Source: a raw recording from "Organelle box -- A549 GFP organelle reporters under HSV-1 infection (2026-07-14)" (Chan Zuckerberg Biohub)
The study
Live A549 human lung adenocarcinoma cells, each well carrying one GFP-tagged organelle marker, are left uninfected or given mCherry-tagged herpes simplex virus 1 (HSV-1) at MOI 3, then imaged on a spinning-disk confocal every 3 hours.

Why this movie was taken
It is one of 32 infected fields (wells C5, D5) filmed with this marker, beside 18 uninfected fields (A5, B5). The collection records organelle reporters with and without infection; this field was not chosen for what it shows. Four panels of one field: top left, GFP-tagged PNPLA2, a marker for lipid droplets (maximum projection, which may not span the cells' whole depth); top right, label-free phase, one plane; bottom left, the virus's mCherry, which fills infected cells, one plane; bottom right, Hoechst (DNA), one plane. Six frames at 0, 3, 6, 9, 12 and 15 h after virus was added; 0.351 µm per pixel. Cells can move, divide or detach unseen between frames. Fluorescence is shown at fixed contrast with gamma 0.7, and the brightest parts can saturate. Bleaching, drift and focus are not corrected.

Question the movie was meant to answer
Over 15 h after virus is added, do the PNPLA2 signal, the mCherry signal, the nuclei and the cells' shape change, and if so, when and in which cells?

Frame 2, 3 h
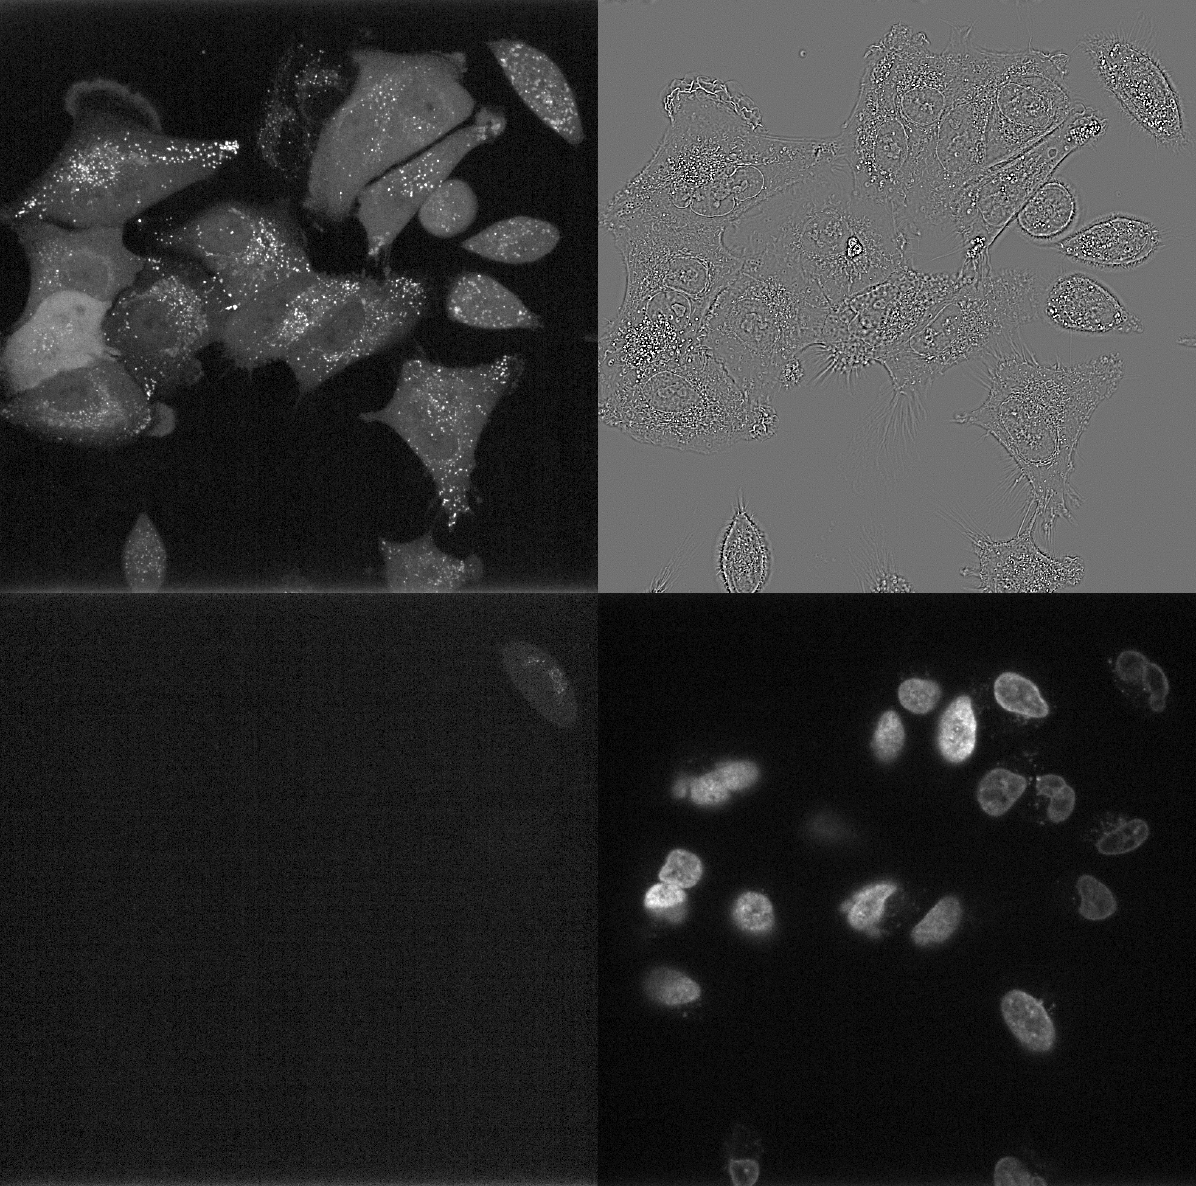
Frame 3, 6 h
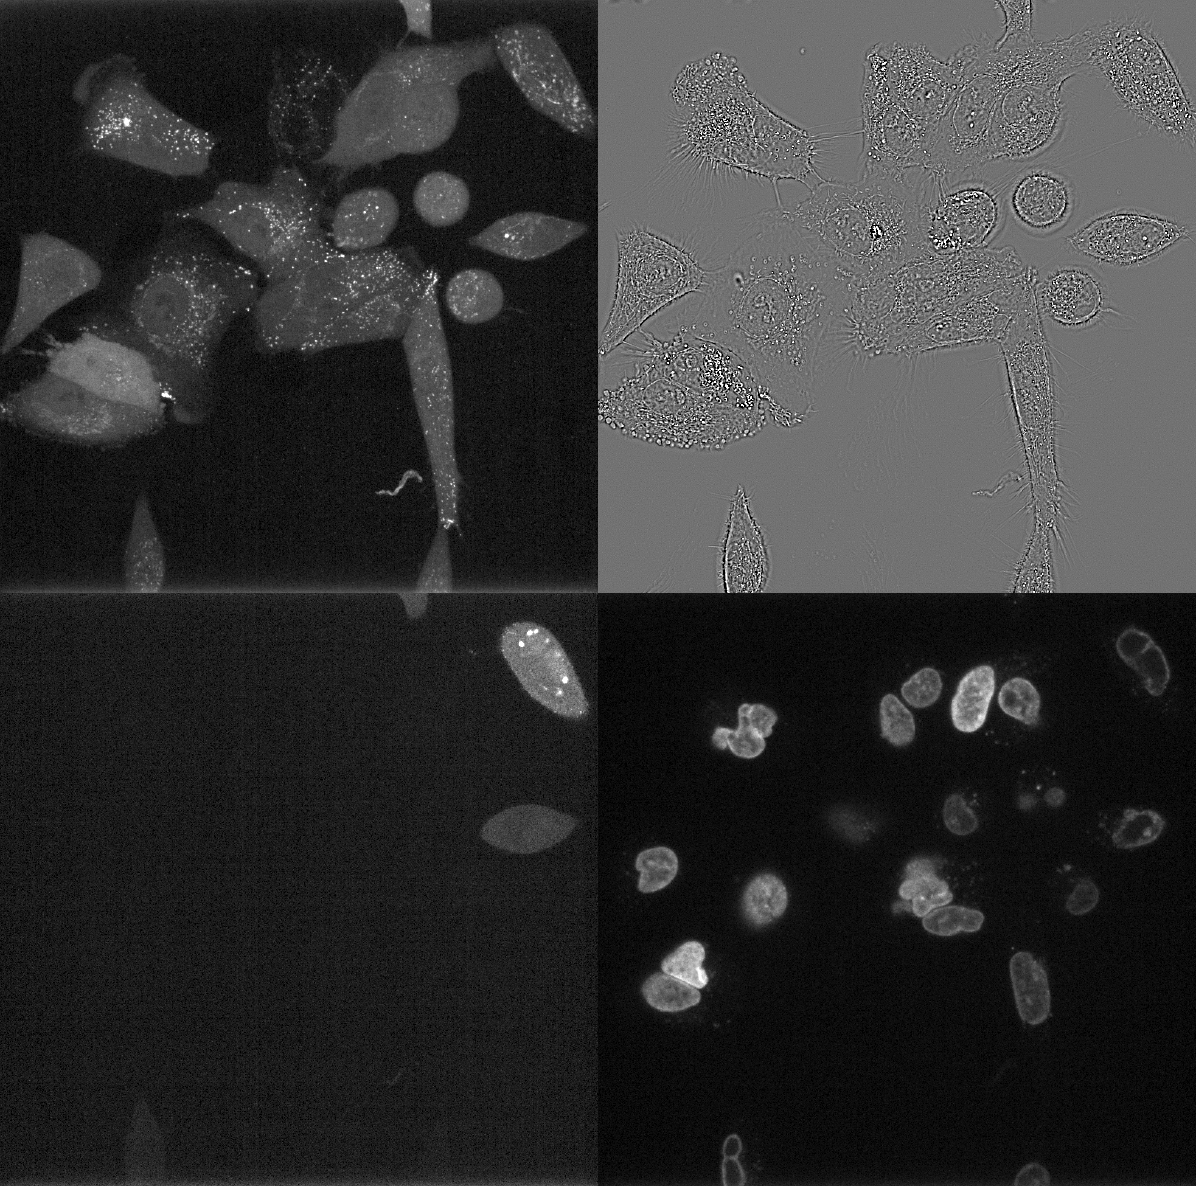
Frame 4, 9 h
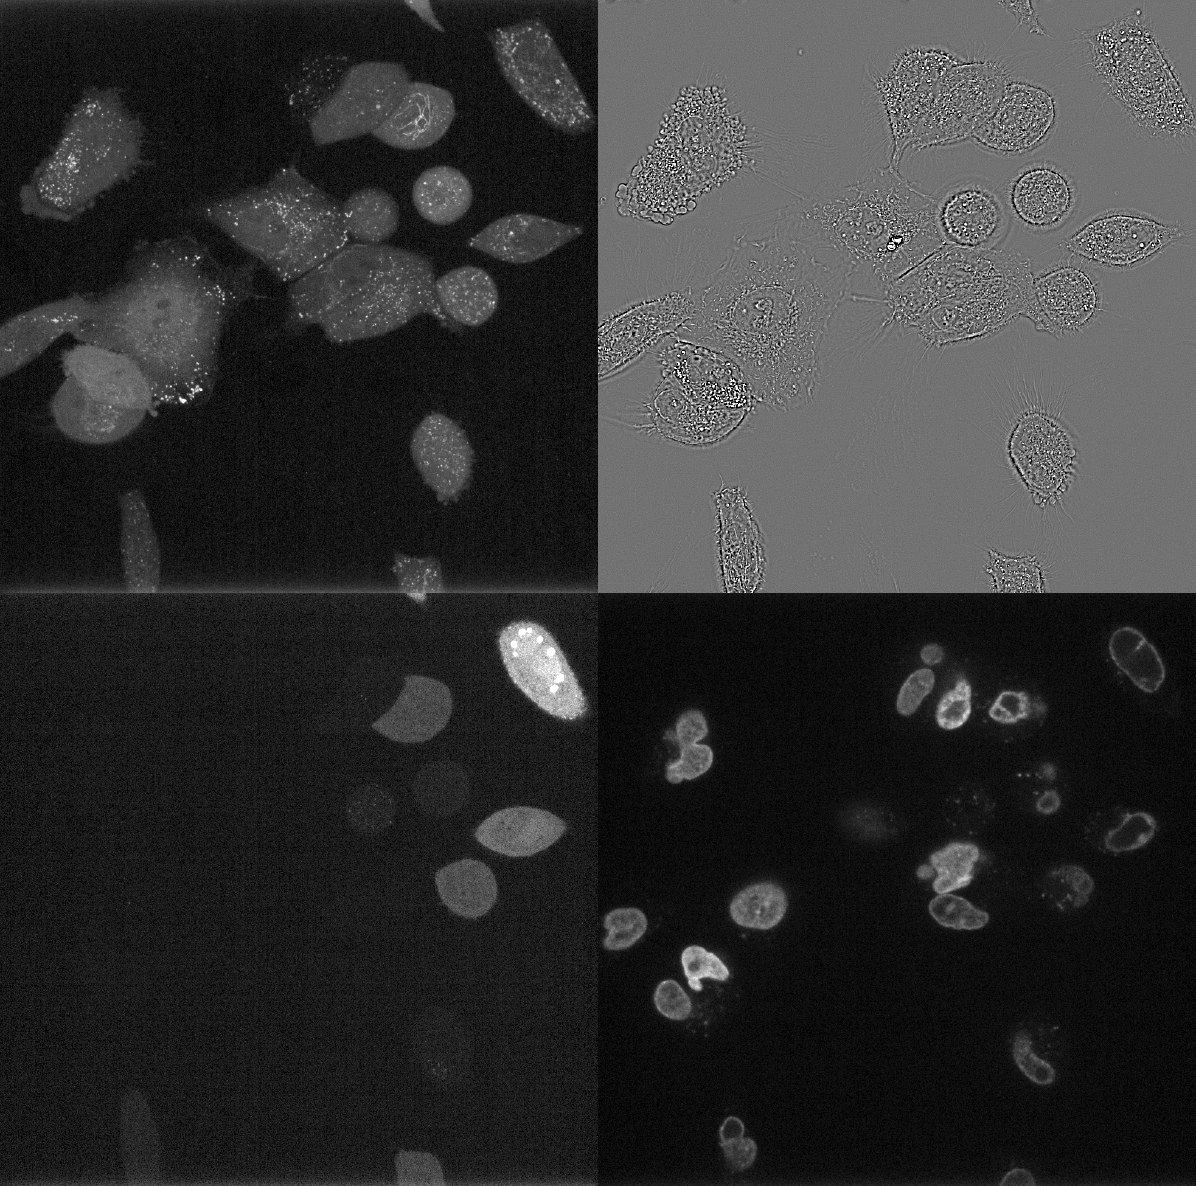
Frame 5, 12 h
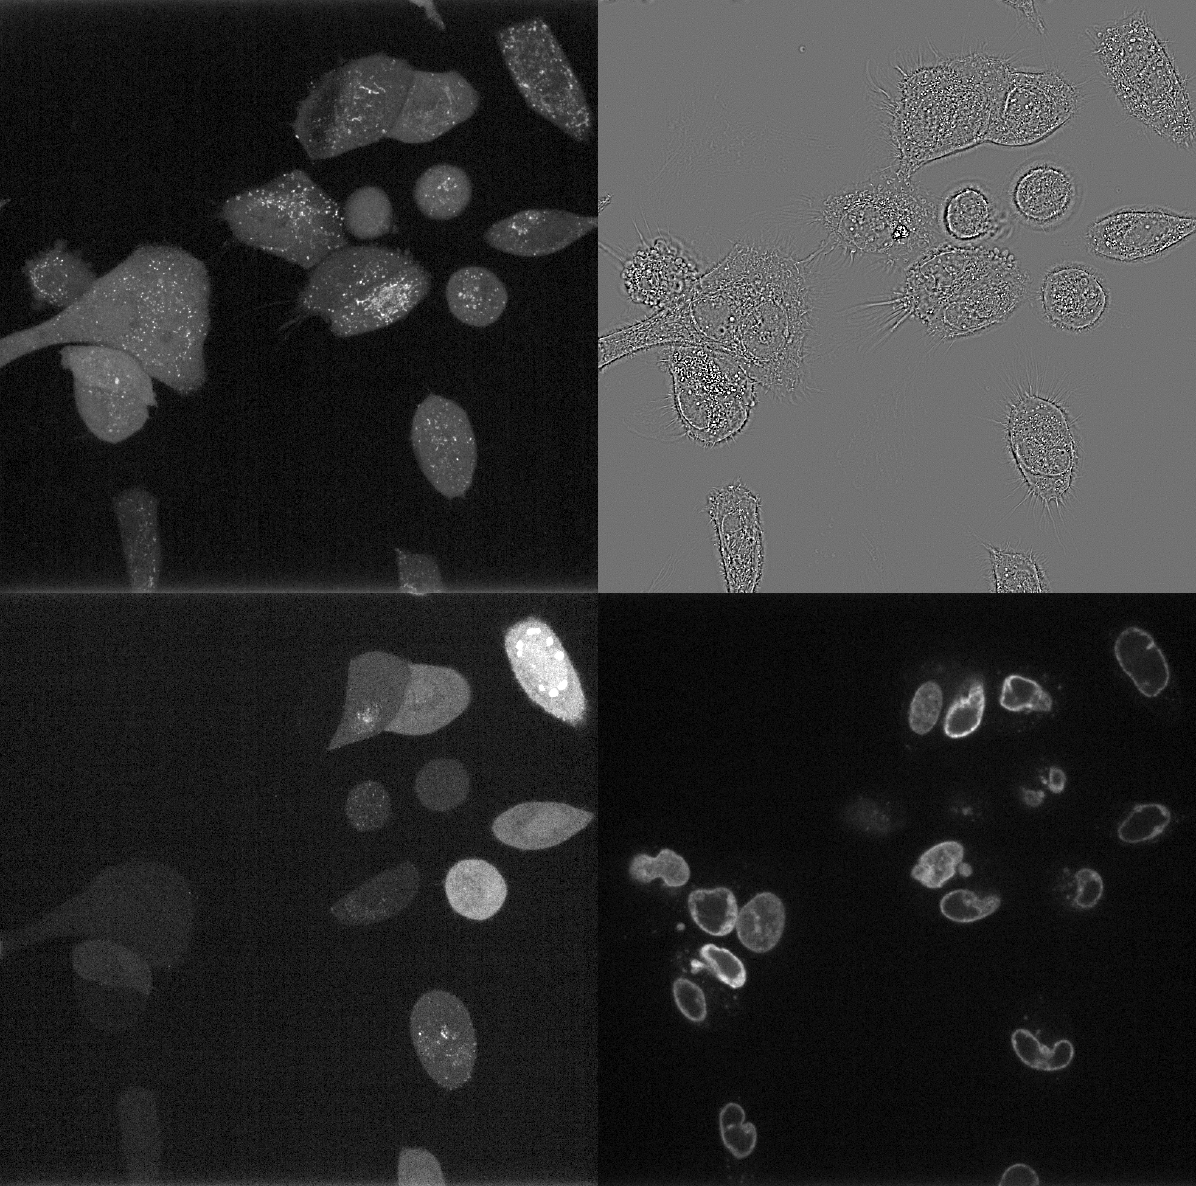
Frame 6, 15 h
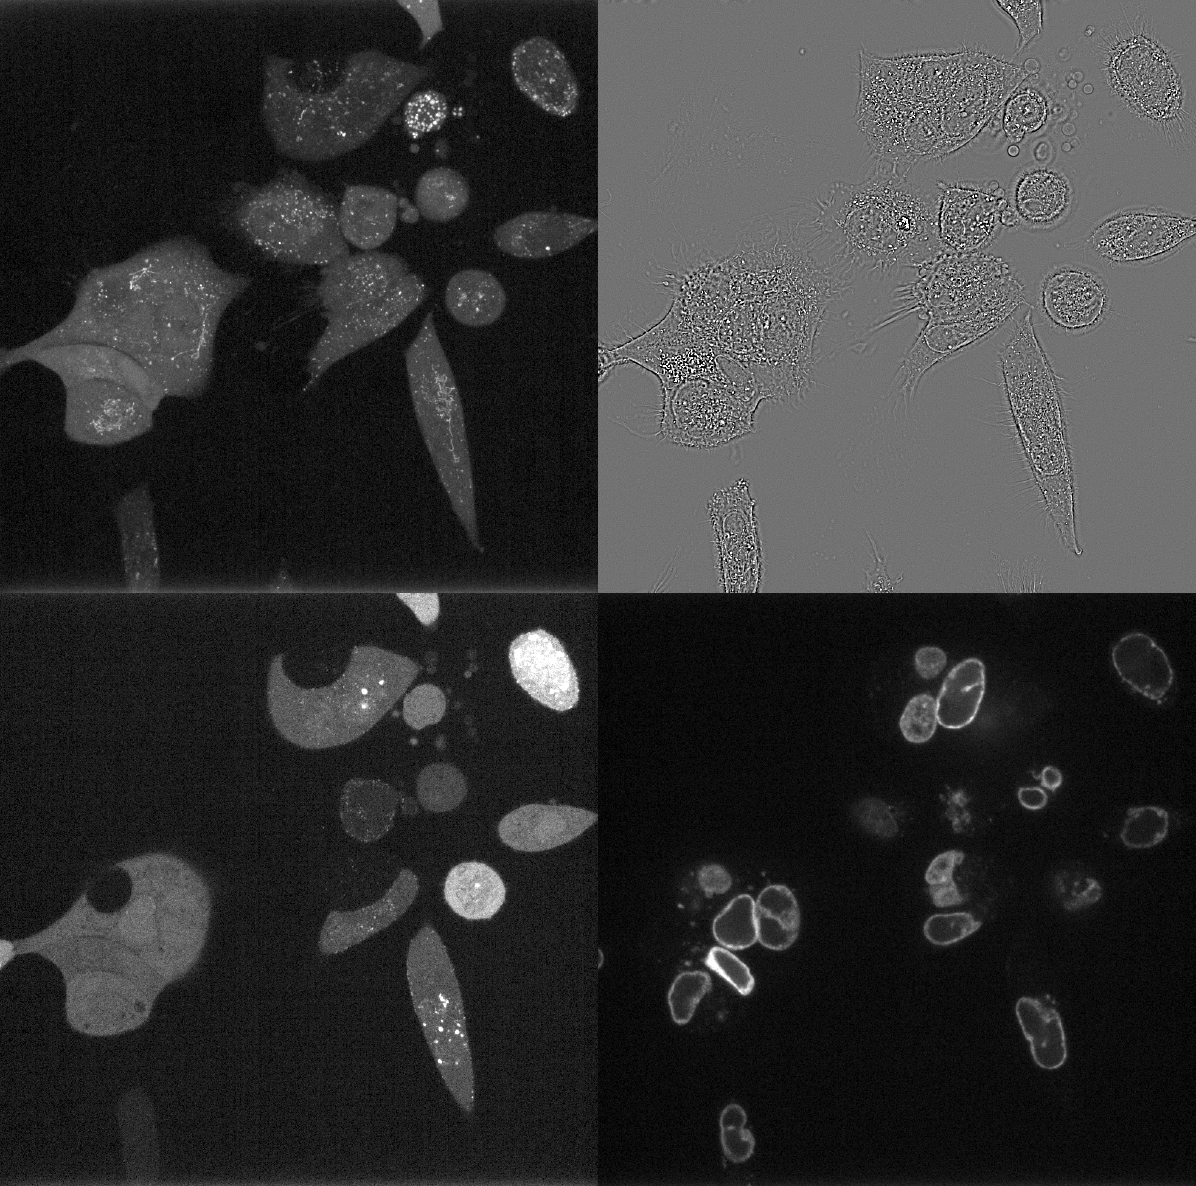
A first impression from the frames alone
Uninfected-looking nucleus hollows within 3 h inside a shared mCherry outline, next to an already hollow nucleus. Seen: at 12 h a hollow and a textured nucleus lie together under faint mCherry. By 15 h mCherry is stronger and nearly even across the group, the textured nucleus has hollowed with thin septa, and the two nuclei abut. Known: HSV-1 can fuse cells, and nuclei gather in syncytia. Inference: if the cells fused, viral proteins made by one nucleus could rapidly convert a second one (heterokaryon spread), a route that skips particle release and entry. Two separately infected, overlapping cells remain possible.

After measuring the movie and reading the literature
Herpes-infected cells may fuse; second nucleus hollows
In one herpes-infected field, two pairs of neighbouring cells look as if they merged, and in one pair the second nucleus hollowed after the first, but nuclei in cells that look unfused hollow just as fast, so the movie does not show infection passing from nucleus to nucleus.

First, what cannot be tested. There is no membrane marker, photobleaching or fusion-blocked control, and frames are 3 h apart. The one causal test available, whether rapid hollowing needs fusion, came out against the reader's idea.

The observation itself holds, as one event. At 12 h a textured and a hollow nucleus touch under one faint mCherry outline; by 15 h mCherry has risen about sixfold and the textured nucleus has opened into two voids divided by a band. Its Hoechst core/rim ratio falls from 0.88 to 0.52 while its neighbour stays near 0.27. The second nucleus already contained mCherry at 12 h, so only its chromatin looked uninfected.

Did the pair fuse? Probably (about 63%). Two outlines at 9 h become one at 12 h, with GFP 233 vs 237 and mCherry 39 vs 34 over the nuclei and no border, while other borders in those frames are visible. GFP is a projection, but mCherry is one plane. The colour history does not help: both cells lacked mCherry at 9 h, and GFP did not settle between its earlier values. A second pair at top right is more convincing. Its unequal cells at 12 h (GFP 137 vs 41-67; mCherry 141 vs 6-9) share one outline at 15 h, with GFP 66-74 and mCherry 210 over both nuclei, as mixing predicts.

Measurements against: 2 of 3 mCherry equalisations in this movie cross borders that persist, and 1 of 2 GFP equalisations is a pair with very different mCherry. Neither colour alone proves fusion; one pair passed both. No pair equalised in three other infected movies, but only C5_1 offered many pairs (0 of 17 GFP, 0 of 12 mCherry).

Did fusion convert the second nucleus? Not shown. Three nuclei in cells with their own outline hollowed within one interval: the lower neighbour here, and two in D5_0, one of them a lone cell. Hollowing follows mCherry level, 1% of nucleus-frames below 8 and 62% at 30-100, and appears in 1 of 385 control nucleus-frames. At MOI 3 the second cell may have had its own virus, and onsets are known to vary by over 3 h. In the second pair the late nucleus was still textured at the end, so conversion followed sharing in 1 of 2.

The nearest opened paper, PMC5962101, calls HSV-1 fusion rare without mutation or drug; chromatin margination is established (PMC6832731). The virus strain here is unrecorded. What remains new is a live example of two nuclei out of step in a probable fused cell, which finer imaging could time.

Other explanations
1. Fusion, with the second nucleus carrying its own virus and hollowing on schedule (about 48%). For: MOI 3; three nuclei in cells with their own outline hollowed within 3 h; hollow fraction follows mCherry (1% below 8, 9% at 8-30, 62% at 30-100). Against: the same uncertainty about fusion. Untested: whether the second cell was infected before fusion.

2. Fusion, with proteins or genomes from the first nucleus converting the second (about 15%). For: the order of events; in the second pair mCherry reached a textured nucleus in a cell nearly negative 3 h earlier. Against: no distinctive speed; no hollowing yet in the second pair.

3. Two separately infected cells touching or overlapping (about 30%). For: overlap is common here; GFP is a projection; the crescent and lower cells reached equal mCherry while keeping a border. Against: overlaps in this group show an edge in the same frames, this pair shows none in either colour, and mCherry is one plane.

4. One cell binucleate from the start (about 4%). It explains the equal pairs in C5_4 and C5_1, multinucleate from 3 h; here two outlines are seen at 6 and 9 h.

5. Focus, projection or display artefact (about 3%).

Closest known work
Nearest: PMC5962101 (opened, passages). It states that cell fusion rarely occurs in HSV-1 infections and that syncytial mutations (gB, gK, UL20, UL24), or salubrinal on wild-type virus, cause it. Same: HSV-1 fusion giving multinucleate cells. Differs: syncytia scored in fixed, stained Vero cells, with no order of nuclear change in the passages read. Left as new: only a live example, in A549 cells, with the two nuclei at different stages.
PMC13556964 (opened, passages): review; clinical isolates rarely syncytial; infected cells fuse with adjacent uninfected tumour cells. Same: the proposed spread route. Differs: no live nuclear timing in the passages read.
PMC6832731 (opened, passages): replication-compartment coalescence moves chromatin to the nuclear edge, from about 4 h in Vero cells. Same: explains hollowing, and probably the band as chromatin between two compartments (inference). Differs: fusion not addressed in the passages read.
PMC5671993 (opened, passages): at MOI 5 mCherry onset varies by more than 3 h between Vero cells. Same: gives staggered neighbours without transfer. Differs: fusion not addressed in the passages read.
PMC5378911, PMC3177890, PMC8472851, PMC1779275: search results only, not opened.

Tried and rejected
Hollowing speed as a signature of transfer: rejected; nuclei in cells with their own outline hollow within one 3 h step.
Equal mCherry as proof of fusion: rejected; 2 of 3 equalisations in the main movie cross borders that GFP still shows. The draw of four nuclei within 0.35 log2 (P = 0.0012) is post hoc and ignores that neighbours share onset times.
Equal GFP as proof of fusion: rejected; 1 of 2 hits, (343,272)/(370,312), kept mCherry 17 vs 157.
A large mCherry jump as proof of fusion: rejected; nuclei with no fusion seen rise from under 10 to 114-650 in 3 h.
Equal nuclei in C5_4 and C5_1 as repeats: rejected; multinucleate from 3 h.
Not done: a GFP-change null over all nuclei; the ten used for comparison come from the pair list of a check. Other hollowing events in a check were not all checked by eye for an own outline; (331,74) in C5_1 lies in a binucleate cell, so I do not count it.

